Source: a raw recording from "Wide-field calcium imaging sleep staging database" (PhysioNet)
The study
A collection of widefield GCaMP recordings from 12 mice at 16.81 Hz, in 10 s epochs that the authors scored as wake, NREM sleep, REM sleep or artefact. As its name says, it is a sleep-staging database.

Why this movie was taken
It is one minute of one recording of many, from mouse Ms11, chosen to include a change of state if there was one, not for what the images show. The authors' scores for successive 10 s epochs are: awake, awake, NREM sleep, awake, awake, awake. The calcium sensor GCaMP is imaged live over the whole dorsal cortex, as processed by the authors; single cells are not resolved. Grey level is signal change: mid-grey is baseline, white +1.6%, black -1.6%, with one contrast for the whole movie. Outside the brain is also black. The front of the brain appears to be up. There are 504 frames over 0 to 60 s, each the mean of 2. Images are enlarged 4-fold; scale not recorded. The whole-brain mean appears to have been removed, so activity shared by the whole cortex is hidden and regions can look opposed. No stimulus is recorded. The movie may be uneventful.

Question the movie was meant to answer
How, if at all, do the spatial patterns of cortical calcium signal differ between epochs scored as awake and as NREM sleep?

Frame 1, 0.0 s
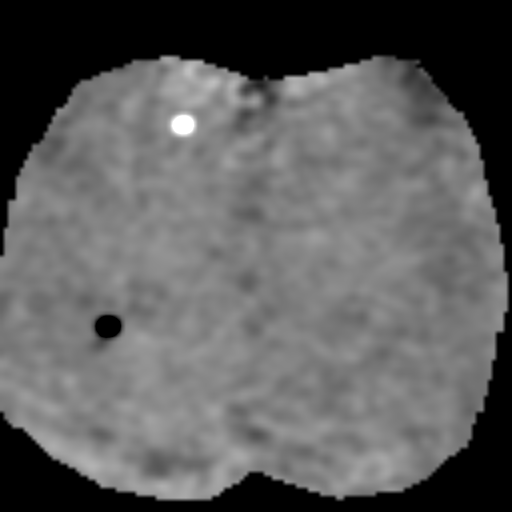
The dorsal cortex of a live mouse fills the view, its two hemispheres meeting at the midline, with frontal and motor areas toward the front, somatosensory areas along the sides, and retrosplenial and visual areas behind. When cortical neurons fire, calcium enters and GCaMP brightens, so each spot reports the pooled activity of many cell bodies and processes; in the Culver lab's mice these are probably mainly excitatory neurons. In other work, awake cortex shows modest, shifting regional patterns, often mirrored across hemispheres through the corpus callosum and shared inputs, while in NREM sleep neurons alternate between firing and silence, making large slow waves. The minute should let us compare these states, but because the shared mean seems removed, only differences between regions remain.

The cortex is now in an epoch scored awake, and no area stands clearly above or below the rest: the signal stays near baseline across both hemispheres, with only weak, fine mottling. Slight departures at the frontal margins, midline and posterior edge probably owe more to vessels or poor signal than to neurons. The two sharp saturated discs in one hemisphere have no counterpart opposite and are unlikely to be neural. One quiet frame cannot itself establish wakefulness.

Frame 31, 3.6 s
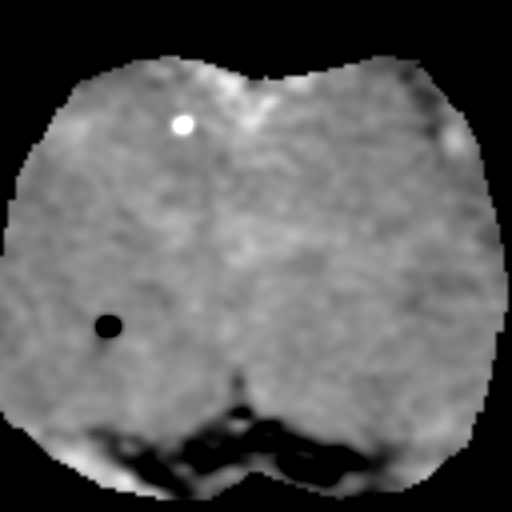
The cortex stays near baseline for about three seconds, then the tissue along its back edge changes abruptly, and this is probably mechanical or vascular rather than neuronal. The back edge first brightens on both sides, reaching the +1.6% limit by 3.3 s while the midline darkens. Within the next 0.1 to 0.2 s it reverses, and by 3.6 s a sharply bounded arch along the posterior margin of both hemispheres is at or beyond the -1.6% limit, with a short spur running forward on the midline. That shape matches the large veins draining the cortex, the transverse sinuses and the back of the sagittal sinus, rather than a cortical area. A likely cause is a movement or strain by the awake mouse: the brain shifts under the skull, or blood fills the sinuses and absorbs more light. The frontal midline brightens as the back darkens, which fits a shift, but no movement is recorded to confirm it.

Before the jolt, parietal and visual cortex of the disc hemisphere sits about 0.2 to 0.3% above baseline with little partner opposite; uneven firing could cause that, but so could blood volume. Elsewhere there is only weak mottling, so no clear wake pattern has emerged. The discs do not change, supporting a non-neural origin.

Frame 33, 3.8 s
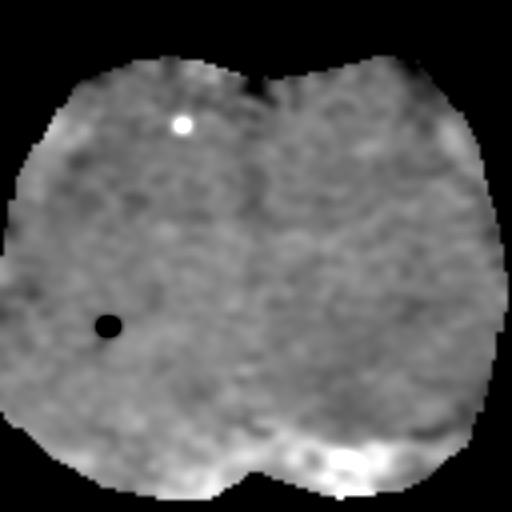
The tissue along the back edge rebounds rather than settling. Within about 0.1 s most of the arch returns close to baseline, and by 3.8 s it is above baseline, reaching the +1.6% limit in the hemisphere opposite the discs. The frontal midline does the reverse, from bright to dark. A swing this large, in opposite directions at the two ends of the midline, best fits the brain and its venous sinuses moving under the skull and back, probably as the mouse moved. The speed weakens my earlier suggestion of blood filling the sinuses, unless a strain changed venous pressure very briefly. Calcium in a neuronal population rarely swings this far this fast, though temporal filtering could have added to the overshoot.

The rest of the cortex dims slightly as the back edge brightens, as mean removal alone would cause. Visual and somatosensory areas still show only weak mottling, so this episode says little about a wake pattern.

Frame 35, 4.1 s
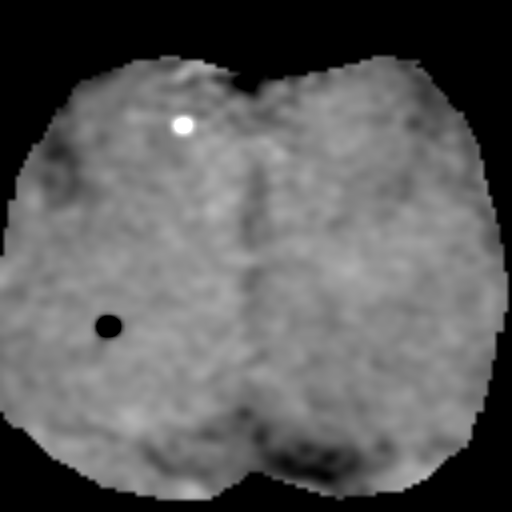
The tissue along the back edge swings yet again, and the disturbance that began by 3.2 s is still repeating rather than settling. By 3.9 s its brightness has shrunk, and by 4.1 s the part beside the midline, opposite the discs, has fallen near the -1.6% limit. Up, down, up and down again within less than a second suggests repeated small movements of the brain and its vessels, though ringing from a temporal filter could add some of the swings.

A narrow dark strip now runs along much of the midline, where the superior sagittal sinus lies. The frontal midline notch is dark too, so front and back are no longer opposed; my simple back-and-forth shift is therefore incomplete, and changing blood absorption in the sinus may contribute.

A dark patch in lateral frontal cortex of the disc hemisphere lacks a clear mirror partner and is hard to assign to neurons. The slight brightening across both hemispheres probably reflects mean removal, leaving no convincing regional wake pattern.

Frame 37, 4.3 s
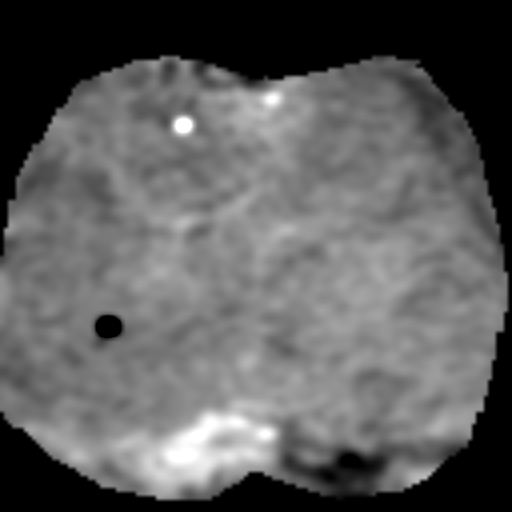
The brain and its veins are probably still moving under the skull, and the movement now looks sideways or rotational as well as front-to-back. At 4.2 s the tissue along the back edge is dark in both hemispheres, but by 4.3 s it has jumped to the +1.6% limit in the disc hemisphere and stays dark opposite, with a sharp break near the midline. Mean removal cannot create such a local split, and visual areas, linked through the corpus callosum, would be unlikely to reverse against each other within about 0.1 s.

Fine, curved light-and-dark streaks now cross frontal and central cortex, as would be expected if surface vessels shifted and exposed their edges. The midline strip fades while the frontal midline brightens, a reversal that makes slow blood filling of the sagittal sinus a weaker explanation than I suggested at 4.1 s. The bright lateral frontal margin seen at 4.2 s is also gone. No regional calcium pattern can be read through this disturbance.

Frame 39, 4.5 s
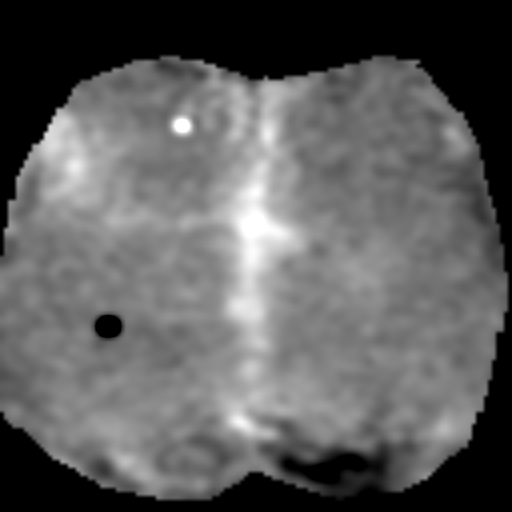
The tissue along the midline now changes as one structure, probably the superior sagittal sinus rather than a cortical area. Brightening starts in its frontal and central parts at 4.4 s and by 4.5 s runs almost its full length, saturating at a central knot with short side branches resembling tributary veins. A simple sideways shift should leave a dark flank beside the bright one, and little is seen. Less blood in the sinus, absorbing less light, could therefore contribute, so I discounted blood volume too strongly at 4.3 s. Medial motor and retrosplenial neurons could add calcium signal, but the strip is too narrow and branched to show that.

The posterior edge still flips: the disc hemisphere falls back near baseline, while the opposite side nearly recovers, then darkens again, so motion probably continues.

Lateral frontal cortex of the disc hemisphere also brightens, with a weaker spot opposite. Movement-related firing is possible there, but unproven amid this disturbance.

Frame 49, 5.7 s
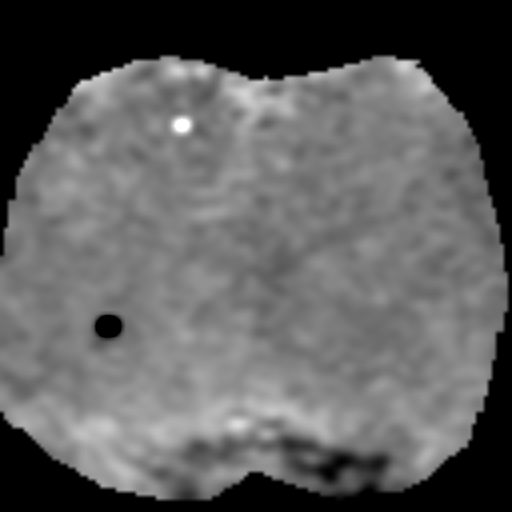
The disturbance is subsiding over most of the cortex, but the back edge is still shifting. The narrow strip over the probable superior sagittal sinus almost vanishes at 4.6 s, returns at its central knot by 4.9 s, then fades; by 5.7 s mainly its frontal end remains bright. A fading rebound fits the brain and its veins settling after movement, with blood volume possibly recovering too, though a temporal filter could also produce it.

The lateral frontal patch in the disc hemisphere dims, rebrightens and fades along with the midline. That shared timing favours a common mechanical or vascular cause, so it weakens the case for local movement-related firing without excluding it.

The posterior edge has not recovered. Opposite the discs it stays dark apart from a brief easing at 4.9 s, as displacement or more absorbing blood could cause. The disc side, mildly bright until 5.5 s, drops within about 0.1 s, so that at 5.6 s darkness crosses the midline behind a bright rim; it is already back near baseline by 5.7 s. Steps this fast fit a moving sinus edge better than slow blood filling. Most of the remaining cortex is back to weak mottling, with no clear regional wake pattern.

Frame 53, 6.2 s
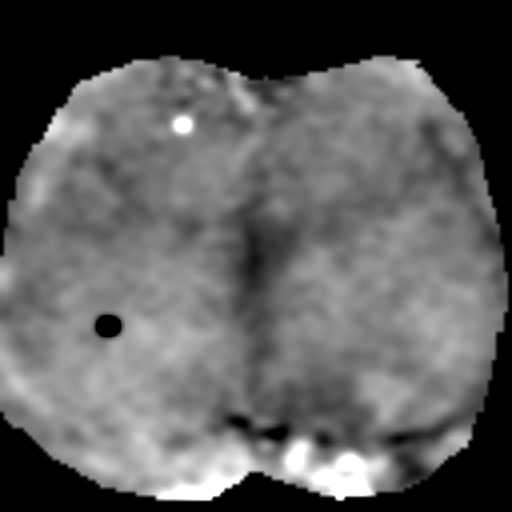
The brain and its veins are disturbed again, probably by another and larger movement, so my 5.7 s reading of a subsiding disturbance was premature. Within about 0.1 s the tissue along the back edge jumps from dark to the +1.6% limit in both hemispheres. It partly fades by 6.0 s, then brightens again behind a thin, broken dark line that probably marks the front wall of the transverse sinuses. Such a sharp bright-dark pair fits a shifting vessel edge.

A slower change accompanies this. The midline darkens at 5.8 s, eases, then deepens through 6.2 s and spreads into neighbouring medial cortex, while parietal, lateral visual and posterior somatosensory cortex brighten modestly on both sides. Mean removal alone cannot create this regional contrast. It is a plausible candidate for a mirrored neuronal pattern, perhaps movement-related, but blood filling the sagittal sinus or tilting of the brain could also produce it. A darker medial visual patch opposite the discs lacks a clear partner.

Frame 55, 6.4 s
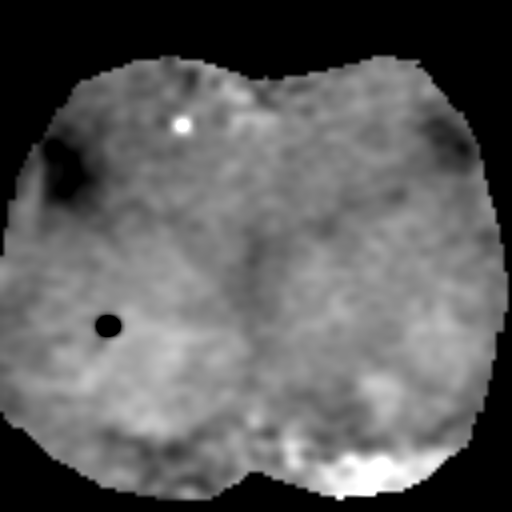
The brain and vessels are probably still moving, and the strongest change has now shifted to the lateral frontal margins. In the disc hemisphere, lateral frontal tissue goes from near or above baseline to the -1.6% limit in about 0.1 s, first as ragged spots at 6.3 s, then as one patch by 6.4 s, when a weaker dark patch deepens opposite. This rough mirroring could reflect falling calcium in orofacial cortex on both sides, but so abrupt an onset, strong asymmetry and a place at the curved edge of the brain better fit tilt or surface-vessel displacement.

The dark midline mostly fades by 6.3 s, so slow filling of the sagittal sinus looks less likely than I suggested at 6.2 s. Parietal and visual cortex stay modestly bright on both sides, more so in the disc hemisphere, so this candidate neuronal pattern does not depend on the dark midline. Motion remains possible: the posterior edge falls near or below baseline on the disc side but stays bright opposite.

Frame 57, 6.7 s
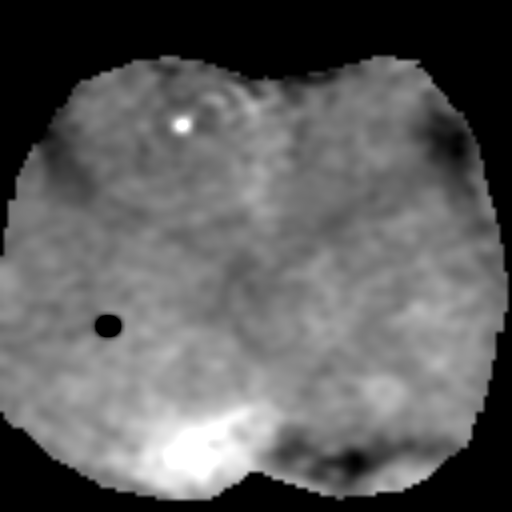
The brain and its veins are probably rocking sideways again. The tissue along the back edge loses contrast by 6.6 s; within the next 0.1 s, the disc side jumps to the +1.6% limit while the band in front of the opposite rim falls well below baseline. This repeats the split seen at 4.3 s, which fits a recurring sideways or rotational movement better than visual areas abruptly firing against each other. The bright zone reaches into neighbouring visual and retrosplenial cortex, so some calcium signal there cannot be excluded.

The lateral frontal patch fades in the disc hemisphere while its counterpart deepens, so tilt explains the pair better than shared orofacial activity. Medial frontal tissue brightens by 6.6 s, then narrows towards a midline strip beside fine curved streaks, probably vessel edges.

Parietal brightening weakens, especially on the disc side, making my mirrored neuronal candidate less convincing. A small lateral visual patch opposite the discs persists, without a clear partner.

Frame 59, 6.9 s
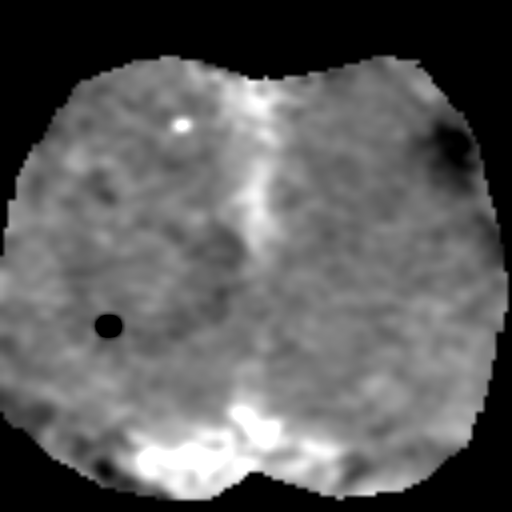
The brain's large midline veins are probably moving again, perhaps also losing blood, as the sideways split of 6.7 s gives way to a pattern centred on the midline. Tissue over the front half of the superior sagittal sinus brightens steadily through 6.8 s to 6.9 s. At the back, the disc side first dims, then returns as sharp-edged saturated pieces that join a bright knot where the sagittal and transverse sinuses probably meet and extend a little into the opposite hemisphere. Less absorbing blood could brighten both ends, as I suggested at 4.5 s, but the stretch between them stays near baseline, so uniform emptying is unlikely.

Medial cortex of the disc hemisphere darkens beside and behind the frontal strip. With no mirror partner, this suits displacement better than a callosally shared fall in firing. The lateral frontal dark patch breaks up on that side but reaches the -1.6% limit opposite, consistent with continued tilt.

The mirrored parietal brightening has largely gone, leaving no convincing wake pattern.

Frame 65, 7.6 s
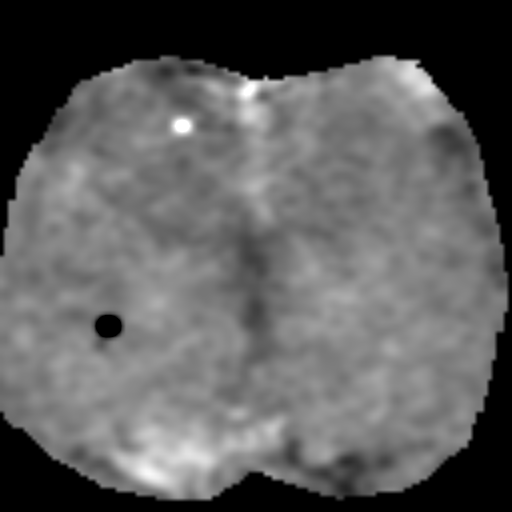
The brain and its veins now seem to be relaxing from one displaced position rather than rocking back and forth. From 7.0 s the back edge keeps the same split, bright on the disc side and dark opposite, and both sides weaken by 7.6 s. The dark lateral frontal patch opposite the discs fades with them.

The superior sagittal sinus probably adds a blood-volume change. At 7.0 s brightness briefly runs almost its full length, filling the gap that I took at 6.9 s as evidence against emptying, so that argument was weak. The strip then fades from its rear half, and its middle darkens steadily from 7.3 to 7.6 s, as refilling with absorbing blood could cause, although movement or filter rebound could too.

Medial somatosensory and parietal cortex brighten faintly on both sides around 7.3 s, more opposite the discs, then blend into a diffuse brightening. Shared movement-related firing is possible, but the overlap with the midline change leaves it unproven.

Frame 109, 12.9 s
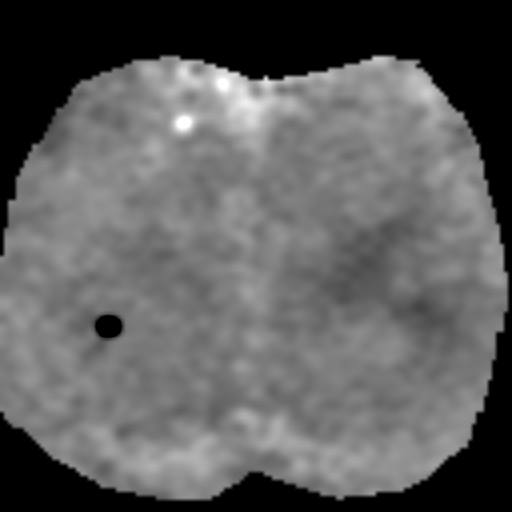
The brain and its veins mostly settle, and weaker, broader differences between cortical areas become readable. The posterior split is gone by 8.5 s, but the relaxation I described at 7.6 s is interrupted. At 11.1 s the back edge brightens sharply, mainly opposite the discs, while both lateral frontal margins and the central midline are dark; about 0.1 s later both margins turn bright, most on the disc side, and by 11.7 s they have dropped back. So quick a reversal is probably another movement. The central midline is dark in most views until 12.0 s, then turns slightly bright by 12.9 s, which could reflect slow changes in sinus blood volume.

Somatosensory cortex opposite the discs now gives a better neuronal candidate. Within a second of the jolt a diffuse dark area appears by 12.0 s, and by 12.9 s it is an oblique band with a more lateral patch, away from the large sinuses, its core about 0.5% below baseline; the disc hemisphere has only a faint partner. Lower firing there than in the rest of cortex, perhaps as movement-related input declines, is a guess. Blood absorption remains possible, and mean removal hides whether firing fell in absolute terms. The epoch is still scored awake.

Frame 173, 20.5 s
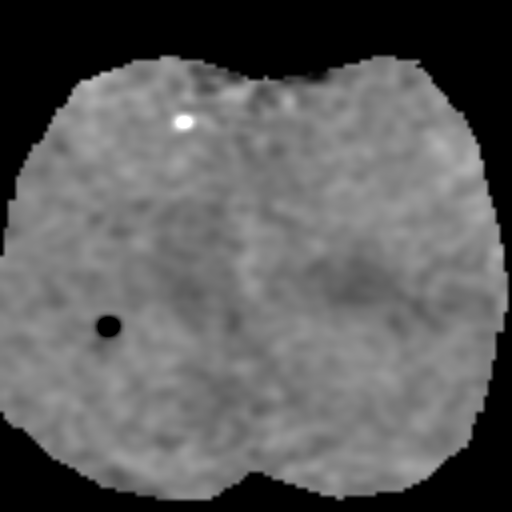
Somatosensory cortex opposite the discs stays below the rest of the cortex throughout this interval, with swings over seconds on top. From its low point near 13 s, about -0.4%, the medial core eases to between -0.1 and -0.2% but never clears, while the lateral extension recovers fully and is above baseline at 15.5 s. Both darken again from 18.0 s, the core reaching about -0.35% near 19.3 s, and weaken by 20.5 s. The lasting step down fits my 12.9 s guess of less movement-related input after the jolt, but the swings need something more, such as a slow fluctuation in local firing or in local blood volume. A fainter medial partner appears in the disc hemisphere at 18.0 and 20.5 s, as callosal or shared input could produce.

The central midline brightens gradually, reaching about +0.35% by 19 s, and a spot at the lateral frontal margin opposite the discs is brightest near 18 s, while the back edge drifts down towards baseline. Drifts this slow could reflect sinus blood or a slight lasting shift of the brain.

The epoch scored NREM has now begun, yet the dark area and the midline brightening predate it, so sleep onset cannot be read from either. No large sleep-like pattern stands out, and mean removal would hide slow waves shared cortex-wide.

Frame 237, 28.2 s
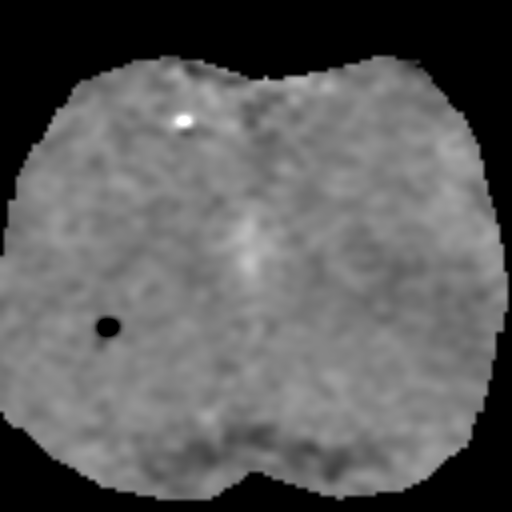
Somatosensory cortex opposite the discs keeps fluctuating against its surroundings during the epoch scored NREM, no more strongly than in the wake just before. Its dark area weakens at 21.8 s, returns obliquely by 23.0 s, weakens at 24.3 s as the lateral part rises above baseline, then is darkest and broadest for this epoch at 25.6 to 26.8 s, before nearly vanishing by 28.2 s. Even then about a quarter of the region lies below -0.2%, against some 40% near 13 s in wake. Grouped pauses in local firing could cause this, but so could local blood volume, and the disc hemisphere shows little match. Faster slow waves are not evident either: between 0.5 and 2 Hz, lateral cortex varies about as little as in the preceding ten seconds of wake, though waves shared cortex-wide would have been removed with the mean.

The central midline continues the brightening that began before sleep, to about +0.65%, and by 26.8 s it spreads into medial cortex, more so opposite the discs. That is wider than I would expect from the sinus alone, so medial motor or retrosplenial calcium may contribute.

The transverse sinuses may hold more absorbing blood: the back edge falls from slightly bright at 21.5 s to dark by 24.3 s and stays so without flipping, unlike the earlier rocking. Mouse cortical blood volume rises in NREM in other work (PMC7758068), but the bright disc's changing shape suggests slight movement too.

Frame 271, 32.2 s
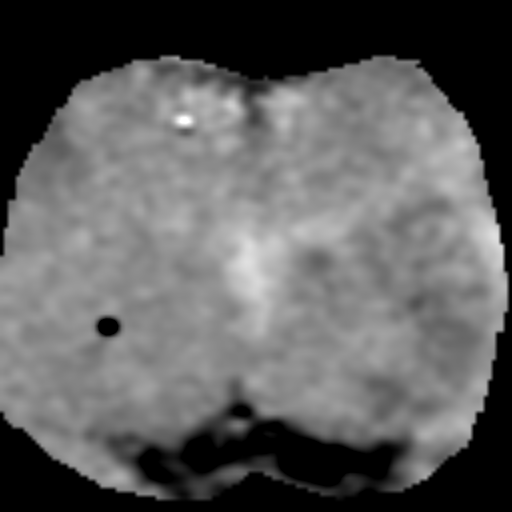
The mouse is probably rousing and moving again, and the brain and its sinuses shift abruptly after several quiet seconds. The transverse sinuses stay only modestly dark through 31.5 s, then by 32.2 s reach the -1.6% limit in both hemispheres, with a short spur along the sagittal sinus, much like the arch at 3.6 s in wake. The lateral frontal margin darkens on the disc side and the opposite lateral margin brightens, which fits tilt. Arousal usually lowers mouse cortical blood volume in other work, so movement or venous pressure explains this darkening better than the blood-volume change I proposed for NREM.

The epoch scored awake began at 30 s, yet the cortical pattern barely changes until after 31.5 s. Medial cortex along the central midline stays bright across that boundary, and the somatosensory dark area opposite the discs keeps fading and returning weakly, so neither pattern marks NREM. Because scores cover 10 s, waking may have come slightly later. The fine somatosensory patches and midline brightening at 32.2 s cannot be separated from motion and mean removal.

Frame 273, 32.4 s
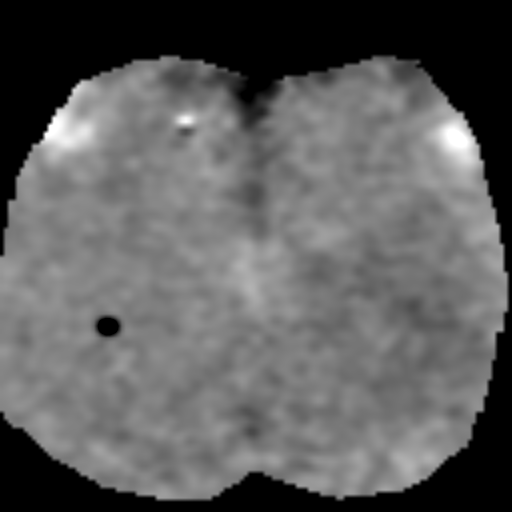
The brain and its sinuses snap back almost at once, so the posterior darkening was brief displacement rather than lasting blood filling. By 32.3 s the tissue over the transverse sinuses has gone from the -1.6% limit to slightly above baseline, and it is nearly flat by 32.4 s. Unlike at 3.8 s, there is no large rebound. The frontal midline darkens as the back recovers, and a weak dark strip extends along the probable sagittal sinus, so the movement is not over.

Both lateral frontal margins now brighten: opposite the discs by 32.3 s, then in the disc hemisphere by 32.4 s, where tissue was dark at 32.2 s. A matched rise fits the sideways tilt I proposed at 32.2 s poorly. Orofacial cortex firing as the roused mouse moves its face is possible, but pitching of the brain or movement at its curved edge is at least as likely.

Medial cortex dims towards baseline, while somatosensory cortex opposite the discs stays faintly dark, outlasting the jolt.

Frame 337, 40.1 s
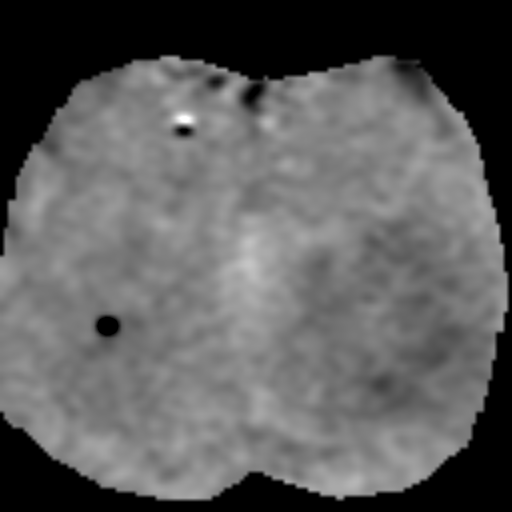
Somatosensory cortex opposite the discs keeps fluctuating against the rest of the cortex while the mouse is scored awake, much as it did in NREM. Its dark area returns by 33.8 s, deepens by 35.0 s, nearly vanishes at 36.3 s, reappears laterally at 37.6 s and is broad again at 40.1 s. Central medial cortex stays bright, and the medial, probably motor, cortex beside it brightens on both sides when lateral somatosensory cortex is darkest, near 34.5 and 39.4 s. Firing could shift between these areas, but mean removal exaggerates such opposition. Since the pattern spans both states, it cannot mark sleep; slow local firing or blood volume could drive it. The disc hemisphere shows only a weak, brief somatosensory partner around 35.0 s.

The jolt is over: the lateral frontal brightening is gone on both sides by 33 s. Opposite the discs alone it returns from about 34.4 to 36 s with no jump at the back edge, so orofacial firing there is possible, though a slow shift at the brain's edge is as likely.

The posterior edge, dark in NREM, is now mildly bright. Less blood after arousal fits, but the deepening dark edge beside the bright disc suggests that the brain may instead have settled slightly displaced.

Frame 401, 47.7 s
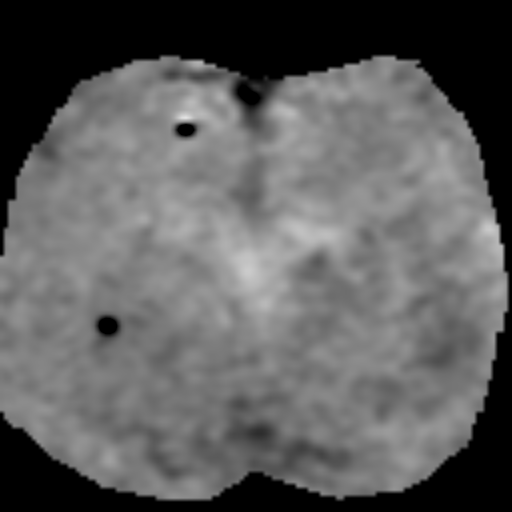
Somatosensory cortex keeps drifting below and back towards the rest of the cortex while the mouse is scored awake, still mainly opposite the discs. There the dark area weakens by 42.6 s, returns laterally at 43.9 s and is deepest near 44.4 s, almost vanishes at 45.2 s, is broad but shallow at 46.4 s, deepens near 47.2 s and is patchy by 47.7 s. The disc hemisphere darkens faintly around 44.3 and 46.4 s, but over these seconds the two sides do not rise and fall together. Shared thalamic or callosal input is therefore poorly supported, and local firing or local blood volume remains as likely.

Central medial cortex stays bright, and medial cortex beside it brightens together on both sides, most at 40.9, 44.4 and 47.7 s, with a clearer limb opposite the discs. Medial motor or limb cortex may be active there, since mirrored rises suit callosal coupling, although the sinus between them varies too and a vein edge is possible.

The frontal sagittal sinus probably varies in blood content or position, darkening at 41.4, 45.2 and 47.7 s. A brief darkening beside the midline at the back edge at 42.5 s and the bright disc's changing shape suggest continuing small movements rather than the settled displacement I proposed.

